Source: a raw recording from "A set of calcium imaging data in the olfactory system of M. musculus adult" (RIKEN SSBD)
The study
In vivo two-photon GCaMP imaging of sensory neuron cell bodies, their axon terminals in glomeruli, and mitral/tufted (M/T) cells, comparing nasal airflow conditions and odors at several dilutions.

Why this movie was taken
It is one recording of that series, in a living adult mouse olfactory bulb. M/T cells (dendrites in glomeruli) are inferred; the GCaMP variant is not recorded. Odor (benzaldehyde 1:100000) and continuous airflow in place of sniff pulses are inferred from file labels; the odor itself may be pulsed. A companion recording uses periodic airflow, one artificial sniff per 0.6 s. Both panels show the same 509 x 24 µm strip, 0.66 µm per pixel. Top: fluorescence in gray, lightly smoothed. Bottom: dF/F against the mean of 41-46 s, 4 µm blur: black no change, red +30%, yellow +80%, white +150% or more, blue -25%, cyan -50%. 188 frames, 0.106 s apart, each the mean of 3 scans, cover 41.0-60.8 s of a 315 s recording. Stimulus times are not recorded; the first of six presentations is inferred at about 48 s from sampled trials of the series. No motion or bleaching correction; detector offset not subtracted. Uneventful footage is possible.

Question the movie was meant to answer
Does fluorescence in this strip change around the presumed odor time under continuous airflow, and if so where, when and in which direction?

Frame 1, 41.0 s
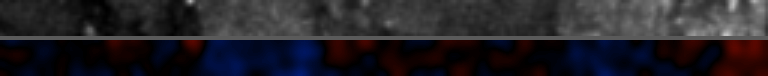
This strip of living olfactory bulb probably crosses several glomeruli, where sensory axons expressing one odorant receptor release glutamate onto the apical dendrites of mitral and tufted cells. Spikes and synaptic input raise calcium in those dendrites, and GCaMP reports it as brighter fluorescence. Periglomerular and short-axon cells inhibit the same circuit, so an odor can excite one glomerulus while suppressing its neighbors. Normally each inhalation delivers odor as a pulse and M/T cells lock to it; olfactory sensory neurons are also known to respond to airflow itself. Continuous flow removes that rhythm, so the test is whether dilute benzaldehyde still drives, or inhibits, these dendrites, and whether the response lasts or adapts.

About 7 s before the presumed odor, the network is at rest but not silent. A patch of brighter neuropil roughly 80 µm wide, about the size of a glomerulus, sits modestly below its own 41-46 s average almost throughout, and a second patch does so more weakly, while the brightest end of the strip is slightly above average. Such coherent shifts probably reflect spontaneous activity shared by dendrites within a glomerulus, although one frame cannot exclude slight tissue motion. The finer mottling is probably mostly noise.

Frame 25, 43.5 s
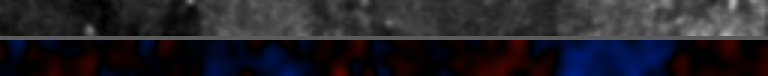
The network is still at rest, with activity waxing and waning separately in two glomerulus-sized patches and no lasting change. The patch nearer the bright end of the strip swings most. It starts slightly below average, climbs to about +10% by 42.6 s, is back at average by 42.8 s, rises again to about +7% at 43.1 s, then falls to about -8% across its whole ~75 µm width by 43.5 s. The other dim patch returns to average within half a second, rises weakly near 42.7 s and is slightly low again now.

These swings stop at the patches' anatomical edges and are not in step, while the bright spots stay put. This favors shared dendritic calcium over sideways motion or laser drift, though small focus shifts remain possible. The likely source is spontaneous receptor-axon input or M/T bursting, spread among sister dendrites by glutamate and gap junctions. Without sniff pulses to align them, glomeruli may drift independently, but that is a guess. An odor response must outlast or exceed these brief swings.

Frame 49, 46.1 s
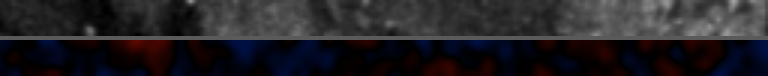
The dendrites are still in their resting state, and the same two glomerulus-sized patches keep fluctuating with no lasting rise. The patch beside the bright end recovers abruptly from its dip to about +12% at 44.1 s, is modestly high again at 44.5-44.8 s, falls to about -9% by 45.3 s, rebounds to about +8% at 45.5 s and +10% at 46.0 s, and is near average now. The other patch follows its own course: slightly up at 43.8 s, slightly low at 44.1-44.4 s, and at its highest resting level, about +5-8%, at 45.3-45.5 s, just as the first patch is at its lowest or only recovering. The bright end dips on its own near 44.4 s.

Calcium therefore rises and clears within a few tenths of a second, probably from brief bursts in sister dendrites. The opposite excursions near 45.3 s argue against a strip-wide focus shift and against a drive common to both glomeruli; the small joint rise at 44.8 s looks like coincidence. Because swings of about 10% recur before the presumed odor, a single rise or dip of that size near 48 s would not be convincing evidence of a response.

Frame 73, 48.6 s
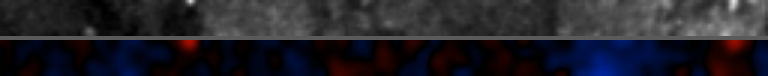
The circuit is still at rest as the presumed odor time passes, and nothing yet exceeds its spontaneous swings. Calcium in the glomerulus beside the bright end rises to about +9% at 46.8 s and +7% at 48.0 s, drops to about -8% at 48.2 s, is back at about +7% only 0.1 s later, and is again about -7% across its ~75 µm width at 48.6 s. The other glomerulus stays slightly low, about -3%, for most of this interval.

The latest dip falls near the presumed odor time, so inhibition by periglomerular or short-axon cells could be imagined. However, this glomerulus has dipped as far several times at rest, and the full rebound at 48.3 s shows two separate lulls rather than one sustained suppression. A passing pause in receptor-axon release or M/T firing is the simpler reading.

A small spot at the edge of the dark gap, probably a cell body or process, brightens gradually from about 47 s. It lies on the strip edge, so slight tissue shift is as likely as calcium entry.

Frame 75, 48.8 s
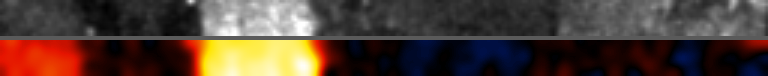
Two glomeruli have abruptly switched on, far exceeding the resting swings and probably marking odor arrival. In one, about 80 µm wide beside the dark gap, calcium is barely raised at 48.7 s, then slightly more than doubles the fluorescence across its whole width by 48.8 s. A second, cut off by the dim end of the strip, rises in step to about +30-35%. Both stop sharply at their borders while the bright spots stay put, so tissue motion cannot explain this.

Synchronous glutamate release from receptor axons probably depolarizes sister M/T dendrites together, with external tufted cells and gap junctions perhaps amplifying the volley. The unequal sizes may reflect different receptor affinities for benzaldehyde.

The glomerulus beside the bright end is still about 6% low at 48.7 s and near average at 48.8 s. Its lull is no deeper than those at rest and ends as the excitation begins, so it is probably spontaneous rather than odor-driven. Whether the excitation lasts without sniff pulses remains open.

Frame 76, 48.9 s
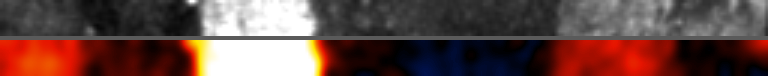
A third glomerulus has joined the excitation. It is the one beside the bright end, and across its ~75 µm width it jumps from near average to about +25% in one 0.1 s step, twice its largest resting swing. The strongest glomerulus climbs from roughly doubled fluorescence to at least +150%, where the display saturates and hides its true level. The one at the dim end gains only slightly.

This staggered recruitment suggests that the same odor front reaches all three, and that the less sensitive receptor axons probably need a little longer to bring their M/T dendrites to threshold. Release from the preceding lull, or excitation relayed by external tufted cells, could also delay the third. Its rise weakens the case for odor-driven inhibition there.

The broad neuropil between the strongest and third glomeruli stays slightly below average in places, as it was a frame earlier. That is too weak to call suppression, but it shows that the excitation is selective.

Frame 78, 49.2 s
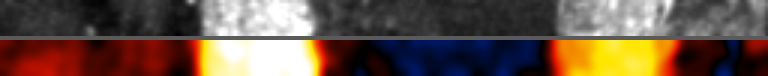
The three excited glomeruli are now on different time courses. The third, beside the bright end, keeps climbing from about +25% to roughly +80% across its width. The one at the dim end has already fallen to about half its peak, and the strongest still mostly saturates the display but eases below that ceiling in part of its width.

A shared odor supply that simply rose and fell would not readily produce these opposite trends, so local circuitry or different receptor sensitivities probably shape each response. At the dim end, M/T drive likely ended within about 0.1-0.2 s, perhaps through periglomerular inhibition of the dendrites and receptor-axon release. The third may be summing weaker input or recruiting M/T cells late.

The dark stretch between the dim-end and strongest glomeruli gains about 10%, and the far edge of the bright end did so a frame earlier. The first is diffuse and probably includes out-of-focus light from its neighbors; the second could be a weakly driven glomerulus cut off by the strip.

The neuropil between the strongest and third glomeruli instead averages about 5% below baseline over roughly 100 µm. Spilled light would raise its signal, so mild lateral inhibition through short-axon cells is plausible, though the dip is shallow.

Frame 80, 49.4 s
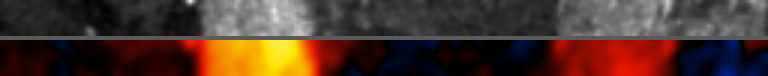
The excitation is fading in all three glomeruli, making this a brief volley rather than a sustained response so far. The declines are staggered: the dim-end glomerulus has been falling since about 49.0 s and is now near average, and the strongest drops from mostly saturated to roughly +55-85%. The third, which peaked last at 49.2 s, falls from about +80% to about +20% in two frames. Because GCaMP fades only as fast as dendritic calcium clears and the indicator unbinds it, M/T firing probably stopped first at the dim end and last in the third.

The decline fits an odor pulse ending, which would need no sniff rhythm. It also fits inhibition from periglomerular cells or receptor-axon adaptation while odor persists. The opposite trends seen at 49.2 s may have been mainly differences in delay and duration, since the third peaked later and then fell too.

The dip between the strongest and third glomeruli is near average in this one frame, which is within its frame-to-frame noise and says little about lateral inhibition.

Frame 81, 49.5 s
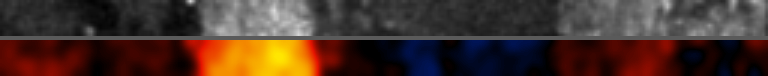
A second excitation is probably beginning before the first has cleared, and the dim-end glomerulus shows it first. Its calcium turns up from near average to about +11% in 0.1 s, several times larger than anything it did at rest, where it held within about 4% of its average. The third glomerulus meanwhile keeps falling, from about +20% to +10%, back within its resting range, so its volley is essentially over.

The strongest glomerulus barely falls and stays near +50-75%. If calcium clearance and the indicator are similar in both, so slow a fall suggests fresh or continuing calcium entry, perhaps from renewed receptor-axon release or M/T firing that outlasts the main burst. Slower clearance after a larger calcium load could also explain it.

The neuropil between the strongest and third glomeruli is slightly low again in two patches, which fits weak inhibition or noise.

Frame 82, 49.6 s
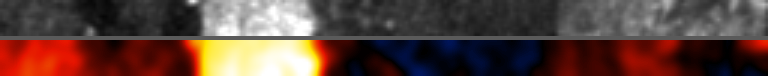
A second volley is now under way, so the odor drive had not ended at 49.4 s. Within 0.1 s, M/T dendrites in the strongest glomerulus jump from about +60% to roughly +110-150% across its width, and the dim-end glomerulus, which turned up a frame earlier, goes from about +11% to +30%. The third still sits at about +10-15%. The first volley, about 0.74 s earlier, also started in these two glomeruli before the third, which suggests a repeated input rather than noise.

The near-plateau in the strongest glomerulus at 49.5 s was therefore probably the foot of this volley rather than lingering input from the first.

Pulsed release from receptor axons, driven by residual breathing, uneven airflow or pulsed odor, could time both volleys. So could rhythmic bursting of external tufted cells, known from other work, although separate glomeruli would then need coupling. In rats, a continuous nasal airflow does not impose a slow respiratory rhythm on the bulb (PMC3027679), which makes ordinary breathing a weaker candidate. Two volleys cannot establish a rhythm.

The neuropil between the strongest and third glomeruli stays slightly low without deepening, so it does not clearly follow this new excitation.

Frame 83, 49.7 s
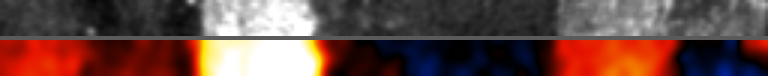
The third glomerulus has joined the second volley, repeating the recruitment order of the first. Calcium across its ~75 µm width jumps from about +12% to roughly +40% in one 0.1 s step, one frame after the strongest jumped. The strongest again saturates the display almost throughout, while the dim-end one stays near +30%.

The third again rises about 0.74 s after its previous onset, so the whole sequence probably restarts from a shared, recurring input. A repeatable lag fits less sensitive receptor axons or a slower relay through external tufted cells. Release from a lull, which I offered for the first delay, now looks unlikely because this glomerulus was slightly above average beforehand. Residual breathing, uneven flow, pulsed odor and coupled network bursting all remain possible pacemakers.

The neuropil between the strongest and third glomeruli stays slightly low, and part of the bright end also dips, but in a single frame both changes are near noise.

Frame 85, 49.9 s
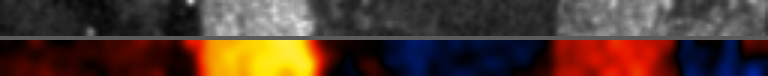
The second volley is already fading and is shorter than the first, most clearly in the third glomerulus, whose dendrites never build beyond about +40% on average. They hold that level at 49.8 s, then ease to about +25%, whereas in the first volley they climbed to about +80%. The dim-end glomerulus drops from about +30% to near average, and the strongest falls from saturation to roughly +65-90%, about 0.3 s after its second onset rather than the 0.5 s it took the first time.

M/T drive therefore probably stopped sooner this time. Receptor-axon adaptation, synaptic depression or periglomerular inhibition recruited by the first volley could curtail it, but so could a briefer odor input. Receptor adaptation alone would not explain why each volley ends so abruptly.

The neuropil between the strongest and third glomeruli has been about 3-4% low over roughly 100 µm in nearly every frame since the first volley began. That persistence, with an onset matching the excitation, makes noise or slow bleaching unlikely. Mild inhibition fits, although a small focus shift cannot be excluded.

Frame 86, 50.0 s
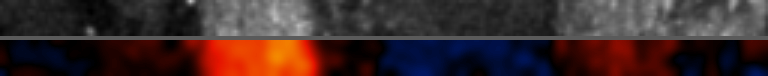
M/T drive has now largely stopped in all three glomeruli, and the second volley is clearing. The strongest glomerulus drops across its width from about +65-90% to roughly +30-50% in 0.1 s, below the level near +60% at which it stalled between volleys. The third falls from about +25% to +10%, within its resting range, and the dim-end glomerulus is near or slightly below average.

So steep a fall in the strongest glomerulus shows that its dendrites and indicator can clear calcium quickly. The 49.5 s plateau was therefore probably fresh input, and the slow clearance I offered then is less likely. If the 0.74 s spacing reflects a real rhythm, a third volley should begin near 50.3 s.

The neuropil between the strongest and third glomeruli stays slightly low over about 100 µm while its neighbors quiet. Lingering inhibition could do this, as could a small focus shift.

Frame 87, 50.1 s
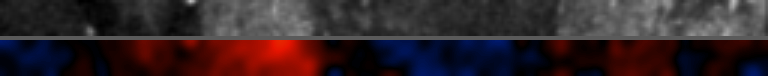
M/T drive stays off, and the strongest glomerulus keeps clearing calcium. It drops from about +40% to roughly +20%, halving in 0.1 s as it did in the previous step, so decay from the second volley continues without the plateau seen between volleys. This supports the view that fresh input held up the 49.5 s level.

The decline is uneven within this glomerulus: the half nearer the third glomerulus averages about +22%, the half beside the dark gap about +15%. That side was also higher at 50.0 s, so some dendrites probably took on more calcium or stopped firing slightly later, although noise contributes.

The third glomerulus averages about +5%, within its resting range. The dim-end one is slightly below average, which could be a mild after-inhibition. The neuropil between the strongest and third glomeruli stays shallowly low. No third volley has started, and none is due before about 50.3 s.

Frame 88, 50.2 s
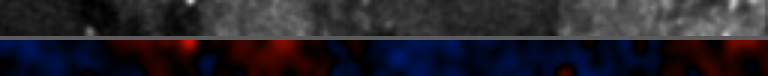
M/T drive remains off, and the strongest glomerulus has nearly finished clearing its second volley. Its dendrites fall from about +20% to roughly +5%, so calcium is decaying with no sign of new input. The highest remnant stays in the half nearer the third glomerulus, which supports the uneven calcium load or shutoff seen at 50.1 s.

The third glomerulus slips slightly below average over most of its width, as it often has at rest. The dim-end one is about 4% low, small but below anything sustained there before the odor, so periglomerular inhibition or a loss of resting input may be starting. The neuropil between the strongest and third glomeruli is low too, so a small focus shift could contribute.

A small spot in the dark gap stays bright, but it lies on the strip edge, where slight tissue shift could do this. The circuit is close to rest just before the next volley would be due, near 50.3 s.

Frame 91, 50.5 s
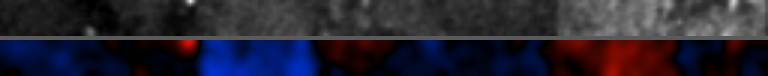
M/T dendrites in the strongest glomerulus have gone from excitation into an undershoot, and no third volley has appeared. The strongest falls to about -4% at 50.3 s, -9% at 50.4 s and -13% across its ~80 µm width by 50.5 s. Its sharp borders argue against general bleaching or drift. Calcium can fall below baseline only if some activity kept it raised at rest, so ongoing firing or receptor-axon release has probably been cut by periglomerular inhibition, after-hyperpolarization or adapted input. The dim-end glomerulus also sits about 5% low, a weaker undershoot but beyond its quiet resting range.

The third glomerulus dips to about -10% at 50.3 s, then rises alone to about +10% across its width, reaching about +20% at its center. That is no larger than its spontaneous peaks before the odor, and it comes 0.85 s after its last onset rather than the 0.74 s between volleys. The strongest and dim-end glomeruli do not join. A resting burst or a rebound from its dip is therefore enough to explain it, and the rhythm I predicted is not supported.

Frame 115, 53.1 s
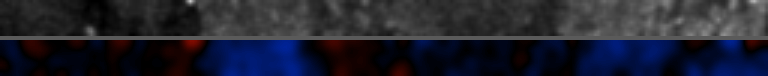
Activity in the strongest glomerulus stays suppressed for more than 2 s, far outlasting its resting dips. Its dendrites hold near -15% from 50.7 to 52.0 s, then recover partway to about -10% by 53.1 s, still within sharp borders. Because GCaMP had cleared quickly after the volleys, this hold probably reflects continuing loss of resting drive. Slow GABA-B inhibition of receptor-axon release, which in mice acts both tonically and when evoked by odor (PMC8578712), adapted axons or M/T after-hyperpolarization could each sustain it.

The third glomerulus returns to near average by 51.0 s and then drifts between about +3% and -8%, no lower than its resting dips. The dim-end glomerulus stays about 5% low until 51.0 s and is near average by about 52 s. The deepest suppression thus follows the largest excitation, which favors a cause within that glomerulus over strip-wide drift.

No further volley appears anywhere in the strip. Residual breathing or uneven flow alone therefore seems insufficient; the volleys probably needed odor, which may now be gone.

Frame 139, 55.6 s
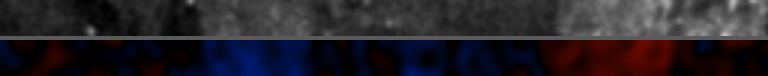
The circuit is back to spontaneous fluctuation, but the strongest glomerulus fluctuates around a lowered level. Its dendrites stay near -5 to -10% until 54.1 s, return briefly to average at 54.2-54.3 s, then fall again to roughly -3 to -9% through 55.6 s. The undershoot has therefore lasted about 5 s, and the momentary recovery suggests that the dendrites can still be driven while resting input or excitability remains reduced. Slow presynaptic inhibition or adapted receptor axons would fit; fixed bleaching would not easily explain the rebound.

The third glomerulus falls to about -11% at 53.3 s, stays mostly low until 54.0 s, then is raised almost continuously from 54.1 to 55.0 s, up to about +11%. It dips slightly at 55.2 s and is again near +8% across its width at 55.6 s. The first rise overlaps the brief recovery in the strongest glomerulus, so common drive or a focus shift could contribute. At 55.6 s, however, it rises alone, within sharp borders, which favors local activity.

These swings stay close to the pre-odor range, so no new odor volley is evident. The 54.7 s peak matches the solitary rise at 50.5 s in size, which makes a spontaneous burst the simplest reading of that event.

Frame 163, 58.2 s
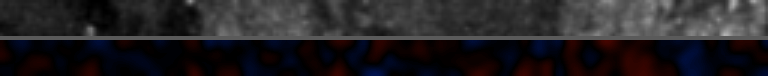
The strongest glomerulus is regaining its resting activity, about 8 s after its volleys ended. Its dendrites rise from roughly -7% at 55.6 s to near average at 56.5 s, slip to about -5% at 56.9 s, then return gradually to average by 57.9-58.2 s. Irreversible bleaching would not reverse like this, so resting receptor-axon release or M/T firing is probably returning as slow inhibition or adaptation wears off.

The third glomerulus swings from about +8% at 55.6 s to -8% at 56.0 s and up to +12% at 56.4 s, then stays mostly 2-8% low until 58.1 s. Two such peaks 0.74 s apart match the volley spacing, but the following second and a half brings no further peak, so this is not evidence for a sustained rhythm without odor. The dim-end glomerulus rises about 5% with the 56.4 s peak, more than its usual noise, so some drive may be shared. The bright end joins the 56.0 s dip, so a focus shift may contribute to that.

The neuropil between these glomeruli is within about 2% of average on most frames, making progressive bleaching unlikely for its earlier dip. No new volley appears.

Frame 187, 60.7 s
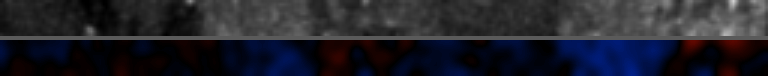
The circuit ends this stretch at rest, with spontaneous swings but no new odor volley. M/T dendrites in the third glomerulus are raised by about 5-8% for much of 58.3-59.3 s, fall to about -5% at 59.9 s, are slightly raised at 60.2 s and low again, about -9%, across their whole width at 60.7 s. The bright end next to it rises by about 8% at 60.6 s during that last dip, which favors a local lull in receptor-axon input or M/T firing over strip-wide drift.

The strongest glomerulus falls to about -7% at 58.5 s, returns to average at 59.0 s, falls again to -7% at 59.6 s, recovers at 60.1 s and dips to about -8% at 60.5 s. It reaches its old average but still spends more time below it, about 3% low overall, so mild inhibition, adapted input or slow baseline drift could remain.

The third glomerulus's swings are irregular in spacing and in size, so they give no support for a resting rhythm that would have paced the volleys. Dilute odor thus probably drove two brief, selective volleys between 48.8 and 50.2 s, followed by suppression lasting seconds in the strongest glomerulus, rather than a sustained response.

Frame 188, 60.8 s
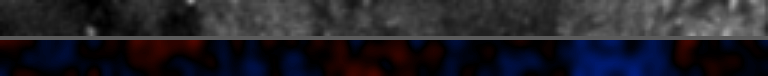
The circuit remains at rest, and no new volley starts in this last 0.1 s. M/T dendrites in the third glomerulus stay about 7% below average across most of its width. The lull seen at 60.7 s has deepened over the last three frames and spans the whole glomerulus, so it is unlikely to be single-frame noise, though it is no deeper than the resting dips before the odor. The strongest glomerulus moves from slightly low to patchily near average, a change within its resting range. That argues against a fixed bleaching offset there, but one frame cannot show that its resting input has fully recovered. The weak rise in the dark gap is probably noise, since baseline fluorescence there is low.

Odor under continuous flow is the likely cause of the two volleys and the suppression that followed, but without recorded stimulus times or a repeat presentation in this stretch, neither the cause nor the pacing of the volleys is settled.

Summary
In each olfactory bulb glomerulus, sensory axons release glutamate onto M/T dendrites, while local interneurons restrain both; GCaMP brightens as calcium enters. From 41 to 48.7 s the circuit rested, and two glomeruli waxed and waned independently by about 5-12%. At 48.8 s the glomerulus beside the dark gap more than doubled its fluorescence and the dim-end one rose by 30-35%. The one beside the bright end joined at 48.9 s and reached about +80% by 49.2 s. All three declined by 49.4 s, the dim-end one first. A second volley began at the dim end at 49.5 s, reached the strongest glomerulus at 49.6 s and the third at 49.7 s, and largely cleared by 50.2 s. The strongest then fell to about -15%, held there until 52.0 s and recovered unevenly over several seconds; the dim-end one was about 5% low until 51.0 s. Spontaneous swings, without another volley, continued to 60.8 s.

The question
Yes for where, when and in which direction; no for the cause. Three glomeruli brighten at 48.8-48.9 s and again at 49.5-49.7 s, the strongest past the +150% display ceiling, far above resting swings. Their sharp borders and the lack of measurable tissue shift argue against motion. The strongest then undershoots to about -15% for over a second. The broad neuropil between the strongest and third glomeruli falls by only 3-4%, but it does so from the first volley onward and beyond resting variation; whether this is inhibition or a small focus shift is open. In the companion recording with periodic sniffs, the same glomeruli respond at nearly the same time and the strongest again undershoots, which supports odor as the cause. Stimulus times are unrecorded, only one presumed presentation is covered, and there is no odor-free control.

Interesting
1. Two volleys began 0.74 s apart, although the resting glomeruli show none of the sniff locking that dominates the companion. There, too, odor excites only two successive volleys, about 0.6 s apart. A brief or pulsed odor supply, residual breathing, or bursting of external tufted cells could pace them. I am confident of two volleys but not of a rhythm. Record respiration and odor concentration, and compare all six presentations.

2. The third glomerulus lagged the strongest by one frame in both volleys, and it lags there in the companion too. Lower receptor sensitivity or a slower relay could cause this. Its later rise at 50.5 s was only about +10%, the size of its resting swings. Confidence in the order is fairly good, but the lag is near the frame interval. Image receptor axons and M/T dendrites together, faster, across odor doses.

3. Suppression was deepest where excitation was largest and lasted seconds. GABA-B inhibition of axon release, receptor adaptation or M/T after-hyperpolarization could lower resting activity. I am sure of the undershoot, which the companion repeats, but its cause is open and slow drift may add to its tail. Block GABA-B receptors locally and image axon terminals with motion and bleaching controls.

